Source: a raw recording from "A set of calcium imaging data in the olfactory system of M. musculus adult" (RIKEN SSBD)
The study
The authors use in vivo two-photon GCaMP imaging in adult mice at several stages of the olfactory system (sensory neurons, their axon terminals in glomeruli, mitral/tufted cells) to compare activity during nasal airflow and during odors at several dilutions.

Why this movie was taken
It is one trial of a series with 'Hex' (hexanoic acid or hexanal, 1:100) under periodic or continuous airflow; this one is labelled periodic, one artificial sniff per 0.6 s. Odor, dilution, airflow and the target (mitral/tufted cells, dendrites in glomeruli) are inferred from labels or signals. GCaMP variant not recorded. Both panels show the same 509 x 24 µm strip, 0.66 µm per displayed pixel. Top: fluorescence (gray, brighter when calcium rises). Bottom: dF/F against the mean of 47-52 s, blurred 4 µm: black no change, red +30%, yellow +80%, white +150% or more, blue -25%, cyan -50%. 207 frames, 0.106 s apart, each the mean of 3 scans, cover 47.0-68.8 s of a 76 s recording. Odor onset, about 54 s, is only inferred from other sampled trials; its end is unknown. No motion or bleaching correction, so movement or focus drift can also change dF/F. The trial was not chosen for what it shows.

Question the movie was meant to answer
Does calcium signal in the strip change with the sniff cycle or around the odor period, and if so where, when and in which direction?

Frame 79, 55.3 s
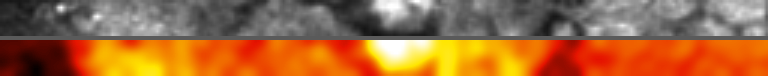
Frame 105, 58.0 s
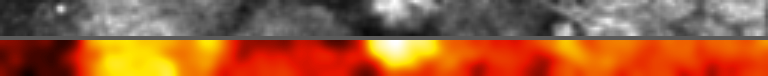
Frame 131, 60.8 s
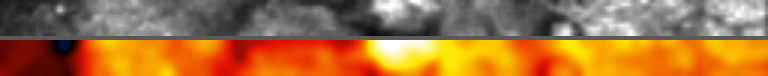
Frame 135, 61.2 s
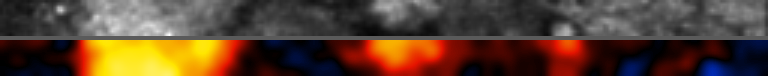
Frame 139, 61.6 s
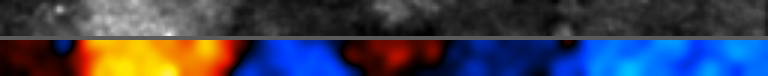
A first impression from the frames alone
One glomerulus flips from leading the air-driven rhythm to running opposite its neighbours during odor. Seen: before odor this territory is among the first to rise in each 0.6 s cycle, and its first odor-period surge at 55.3 s still comes roughly on the airflow schedule. From about 56.4 s it peaks as the other tufts fall (dims at 58.0 and 60.8 s, bright at 58.1, 59.4 and 61.2 s), and it keeps this phase until about 63.4 s. The flip therefore develops over about two sniffs. Established: odors can set glomerulus-specific sniff latencies. Inference: an early air-driven component is lost or masked while a slower odor component builds. This could arise from transduction kinetics in its sensory axons, or from rebalanced inhibition. Continuous-airflow companion trials reportedly show a similar lag, which favours odor input as the source.

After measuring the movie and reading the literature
One glomerulus falls out of step during odor
In 4 of 4 trials in what looks like one field of one mouse, one glomerulus first brightened together with its neighbours when odor arrived, then over about three to five pulses ended up dimming as they brightened, including in 2 trials that had no earlier airflow rhythm.

Tests that could not be run come first: unaveraged scans, other dilutions or animals, sensory axon imaging, varied sniff period and inhibitory block. The cause is therefore untested, and the count is one glomerulus in what looks like one field, in 4 of 4 trials.

Each territory in this strip brightens once per artificial sniff. Before odor, the broad left glomerulus (A) peaks 49 ms before D, like B, E and F. Its first odor peak is still within 20-30 ms of D's, in 4 of 4 movies. From 56.2 to 60.8 s it peaks about 200 ms before D, while the other five territories stay within 40 ms of D's earlier phase, and its changes become anticorrelated with D. The first reader's observation holds with two corrections: the gap is 100-120 degrees of lead (or 240-260 of lag), not a full reversal, and it takes three to five cycles, not a flip in two. A fixed-phase synthetic on the same baseline shows no change; motion is small; neuropil subtraction keeps it, and all 13 sub-blocks show it. Averaging three scans affects all territories alike and cannot create it.

The interpretation is partly supported. In 2 of 2 continuous-airflow trials A has no rhythm before odor, yet starts nearly in phase with E and ends about 185-190 ms ahead. Masking of an air-driven component is thus not required; odor input is sufficient. The phasor path is near a straight line in 4 of 4 and amplitude dips in 3 of 4, which suits an early component handing over to a second, shifted one. Whether the second is a pulse-locked trough or a delayed excitation, and whether it arises in the nose or the bulb, is not shown.

Several measurements went against my first draft. The return to normal phase after odor disappears with neuropil subtraction. Phase does not follow brightness: levels of 2.34 and 1.16 go with -36 and -213 ms, at opposite ends of the response. The trough that A makes while neighbours skip a peak (2 of 2 periodic trials) is shallow, and spot C stays rhythmic after odor, so inhibition from neighbours is not excluded.

What is known: odor shifts M/T phase (Iwata et al. 2017, not opened, summarised in PMC12506969), and M/T timing changes from first to later sniffs (PMC4672005). What remains is modest: in this glomerulus, an in-phase start and a later shift, with or without a prior airflow rhythm.

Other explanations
1) First reader: early air-driven component lost or masked by a slower odor component. Against: same change in 2 of 2 continuous trials without an air rhythm; subtracting a constant pre-odor air phasor leaves a remainder that still moves from -160 to -262 ms. Could add to the effect in periodic trials. 0.1 as main cause.

2) One component whose phase slides. For: gradual peak intervals. Against: near-straight phasor path and amplitude dip, though neither is decisive. 0.15.

3) Lateral inhibition by the imaged neighbours. Against: in 2 of 2 periodic trials A has a trough (61.45 s, 61.20 s) while B-F fall without a peak; but that trough is shallow, about 0.25-0.35 against usual 0.6-0.8. For: A troughs about 100 ms after D peaks; spot C's rhythm stays strong after odor (0.71 dF/F0), so my earlier remark that neighbours are weak then holds for B, D, E and F only. 0.15.

4) Movement, neuropil, detrending, saturation or 3-scan averaging. Against: checks. Below 0.05.

5) Mixed early and late sub-regions in A. Against: 13 of 13 sub-blocks change in 4 of 4 movies. Cell types mixed within each block are not excluded.

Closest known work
Nearest opened: PMC4672005 (passages read): M/T latency and amplitude change from the first to later sniffs of an odor, resembling dilution. Same: timing changes over successive samplings. Differs: spikes in awake mice; no reversal of one glomerulus against neighbours in the passages read.

PMC12506969 (passages read): summarises Iwata et al. 2017 (not opened): odor shifts M/T phase, lost without mechanical stimuli. Same: odor phase shift. Differs: here the change also occurs in 2 of 2 continuous-airflow trials, where the odor seems pulsed.

PMC7378796 (passages read): sniff-locked M/T calcium; mitral phase advance in excitatory odor responses, citing Fukunaga 2012 and Igarashi 2012. No change over pulses in the passages read.

PMC8369031 (review, passages read): sensory neurons attenuate at high rate or concentration (citing Ghatpande and Reisert 2011), and M/T population patterns reorganise over breathing cycles.

PMC7198493 (passages read): neurons lacking OMP are silenced by repeated odor or 2 Hz puffs; wild-type and heterozygous neurons largely keep firing, so it is weak support for silencing in this mouse.

PMC6597857 (passages read): diverse inhalation-linked M/T dynamics; suppression more common at 2 Hz.

Left as new: the in-phase start and the change over 3-5 pulses in one glomerulus, with or without a prior air rhythm.

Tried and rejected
Rejected as causes: duplicate frames or saturation; clock change; motion, about 0.2 px in odor and 0.3-0.5 px after; neuropil spill during odor; rising baseline; spatial mixture down to about 5 µm blocks.

My own claims withdrawn: that phase slides back as brightness decays (neuropil subtraction removes it); that phase tracks brightness (hysteresis); that one sliding component is shown (near-straight phasor path).

Excerpting: frames average 3 scans (0.106 s, about 5.7 per cycle), too coarse for waveform shape, but neighbours averaged alike keep phase, so averaging cannot create it. The strip is 24 µm tall and ends at 68.8 s, so late recovery and unseen neighbours are missed. Unaveraged scans, dilutions and other animals were not available. Spot C also changes after odor; not pursued.

